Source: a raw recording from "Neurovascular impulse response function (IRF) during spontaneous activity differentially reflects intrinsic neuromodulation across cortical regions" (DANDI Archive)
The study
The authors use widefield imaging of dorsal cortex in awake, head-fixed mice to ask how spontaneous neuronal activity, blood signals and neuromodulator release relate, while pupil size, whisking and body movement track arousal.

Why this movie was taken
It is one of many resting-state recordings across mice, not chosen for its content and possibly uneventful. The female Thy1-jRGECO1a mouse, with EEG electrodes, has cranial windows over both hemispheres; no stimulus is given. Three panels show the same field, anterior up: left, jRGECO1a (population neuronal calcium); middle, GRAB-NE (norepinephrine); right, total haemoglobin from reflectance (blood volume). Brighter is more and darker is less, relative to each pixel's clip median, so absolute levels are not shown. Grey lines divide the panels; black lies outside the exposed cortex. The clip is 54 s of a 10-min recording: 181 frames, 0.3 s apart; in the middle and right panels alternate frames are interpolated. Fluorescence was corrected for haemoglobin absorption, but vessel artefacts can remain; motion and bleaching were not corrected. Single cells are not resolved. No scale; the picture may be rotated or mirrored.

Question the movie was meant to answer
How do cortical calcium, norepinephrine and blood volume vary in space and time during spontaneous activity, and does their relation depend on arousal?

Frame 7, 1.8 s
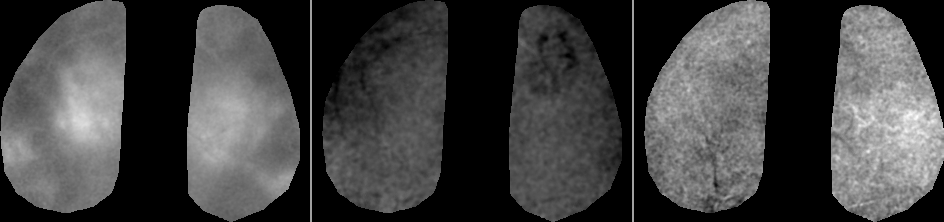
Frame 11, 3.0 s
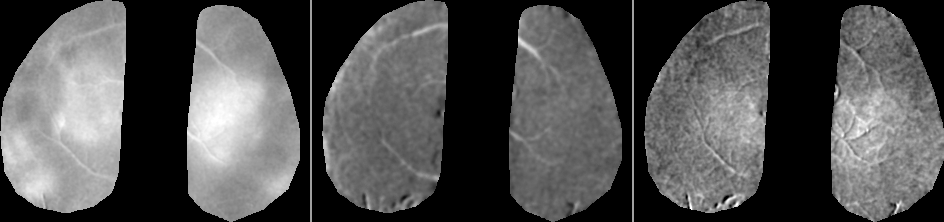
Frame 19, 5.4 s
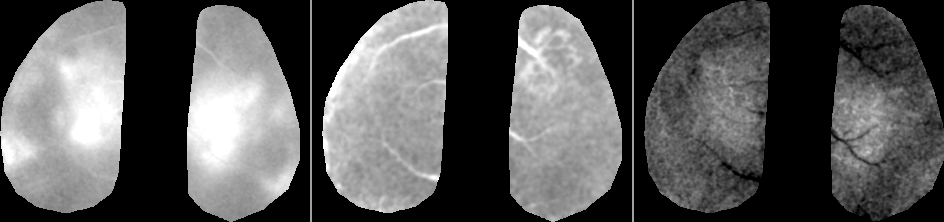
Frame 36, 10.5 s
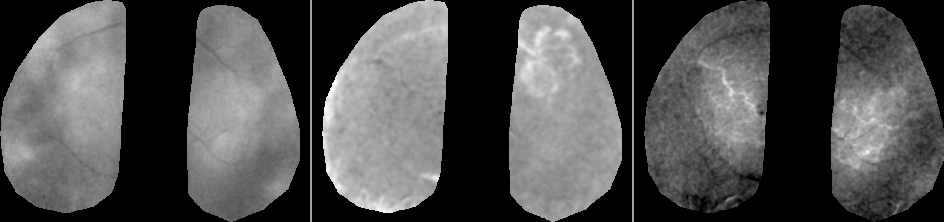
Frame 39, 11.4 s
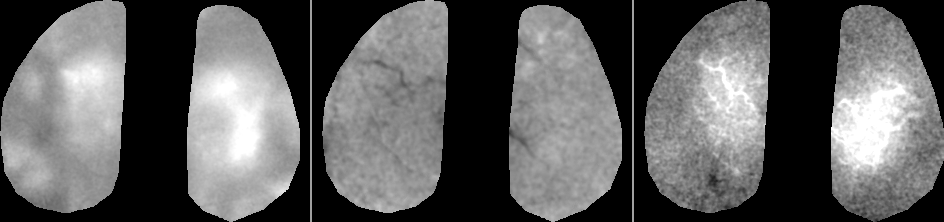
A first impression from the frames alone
A posterior vessel is emptied while central cortex is full in arousal, and filled while central cortex is depleted in quiet. Seen: this vessel is darker than its surroundings at 1.5-1.8, 9.0, 11.4-13.8 and 19.5 s. It is brighter than its surroundings at 21.0, 32.4-33.3, 35.4, 38.1-38.4, 43.2, 46.2, 49.2 and 51.6 s. It is dark when central tissue and arterioles are most filled (11.4-13.8 s) and bright when central tissue is depleted (35.4, 49.2 s). Other branching vessels fill and empty with the central tissue, and the notes do not describe this one. Inference: it could feed a territory constricted during arousal (blood redistributed from posterior to medial cortex), or be a vein with different timing. A slow positional drift could also reverse a median-referenced line.

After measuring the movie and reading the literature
A posterior vessel refills as the mouse calms
In two of two recordings of one mouse, a blood vessel at the back of the brain went from holding less blood to holding more while the pupil shrank, but whether arousal caused this, and what kind of vessel it is, remain untested, and the idea that it trades blood with the central cortex failed in the second recording.

Two tests stand against the strongest reading. After linear time is removed, the vessel's contrast no longer falls with pupil in this clip (+0.19; -0.23 in the second), so arousal cannot be separated from elapsed time. And the proposed opposition to central cortex holds in 1 of 2 clips: in the second the correlations are positive.

What is seen is firm. A forked posterior vessel in the image-left hemisphere is darker than its flanks through most of the first 20 s, in pulses, and brighter in pulses after 31 s. The change is +0.61 uM here and +0.24 uM in a second movie of the same mouse; none of 1728 and 1783 matched lines elsewhere reached those values. The pupil shrinks in both clips. That is 2 of 2 clips, one vessel, one animal; the vessel cannot be identified in the four other mice.

Could processing have made it? Each pixel's clip median is subtracted, so only change is shown: "emptied" and "filled" are relative, and any steady trend will cross zero mid-clip. The trend itself is not made by subtraction. The difference across the vessel is a single even peak, frame-difference modes remove almost none of it, and interpolated frames agree with real ones. A neighbouring oblique vessel changes slightly, so some displacement exists, and focus was not measured. The 54 s excerpt contains one pupil decline and could give a chance match.

The vessel follows its own flanks in absolute terms (r = 0.90). In the main clip local tissue rises with it, in the second less. In the main clip outer cortex loses blood and the medial centre gains it when the pupil is wide. An ordinary artery of the outer territory, dilating as arousal falls, is therefore the best account, at about 0.45. Its coupling to tissue is modest (0.26, 0.45), and NE gives p 0.38. A dural vessel is the main rival. Cause, vessel type and depth are untested; HbO and HbR are absent.

The nearest paper opened reports dural constriction beside pial dilation in running mice; draining and meningeal veins losing haemoglobin early in locomotion and dilated arterioles in sleep are related. The dataset abstract already names norepinephrine-associated vasoconstriction; the paper itself could not be found. What remains new is small: one reversing posterior vessel in one mouse. All ten minutes of registered reflectance would decide.

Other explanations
1. Dural (meningeal) vessel constricted early, during movement: 0.25. For: dural vessels mostly constrict while pial ones dilate; crosses an oblique vessel, modest tissue coupling. Against: local tissue moves the same way. Not excluded.
2. Slow change over the clip unrelated to arousal (vascular tone drifting with time): 0.12. For: time predicts C as well as pupil (+0.63 main; +0.45 second). Against: nothing decisive in 54 s clips.
3. Vein with different timing: 0.08. For: veins lose HbT early in locomotion. Against: change lasts ~30 s. No oxygenation to decide.
4. Positional or focus drift: 0.06. For: small oblique-vessel changes, +0.18 uM in the main clip and a dipole-like profile in the second. Against: even profile, survives removal of motion-like modes, repeats. Focus is less well excluded.
5. Blood redistributed from posterior to medial cortex (first reader): 0.04. For: right centre r -0.52. Against: same-hemisphere centre p 0.17; sign reverses in the second movie.

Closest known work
Nearest: PMC4181491 (opened): in running mice 29 dural vessels constricted (-11.2%), 8 did not respond and 3 dilated, while all pial vessels dilated. Same: vessels in one field with opposite sign in an active state. Differs: two-photon diameters with known depth, somatosensory cortex, locomotion. Left as new: only one posterior vessel of unknown depth reversing over a pupil decline in 2 clips of one mouse.
PMC11931294 (passages): HbT falls in draining and meningeal veins at locomotion onset while whisker-region vessels fill. Differs: seconds, veins.
PMC7758068 (passages): HbT and arteriole diameter larger in sleep than wake. Differs: sleep state.
PMC12361817 (passages): intermittent vasomotion from arterial walls in awake mice. Differs: no state-dependent reversal in passages read.
PMC7556878 (not opened, abstract only): locomotion dilates somatosensory arteries; opposite sign, other region.

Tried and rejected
Lateral drift: even profiles and little loss after removing motion-like modes. Interpolation: even and odd frames agree. Exchange with the centre: sign reverses in the second movie. Cross-mouse test of vessel against territory: not clearly above its null, not used as support. Oblique-vessel control: first scan missed its centre line; the repeat shows small changes, so some displacement exists. GRAB and calcium contrast: check only, both haemoglobin-corrected. The ~0.37 Hz oscillation may be vasomotion or an alias of breathing or pulse (0.6 s sampling). Excerpting: not testable without the other nine minutes.

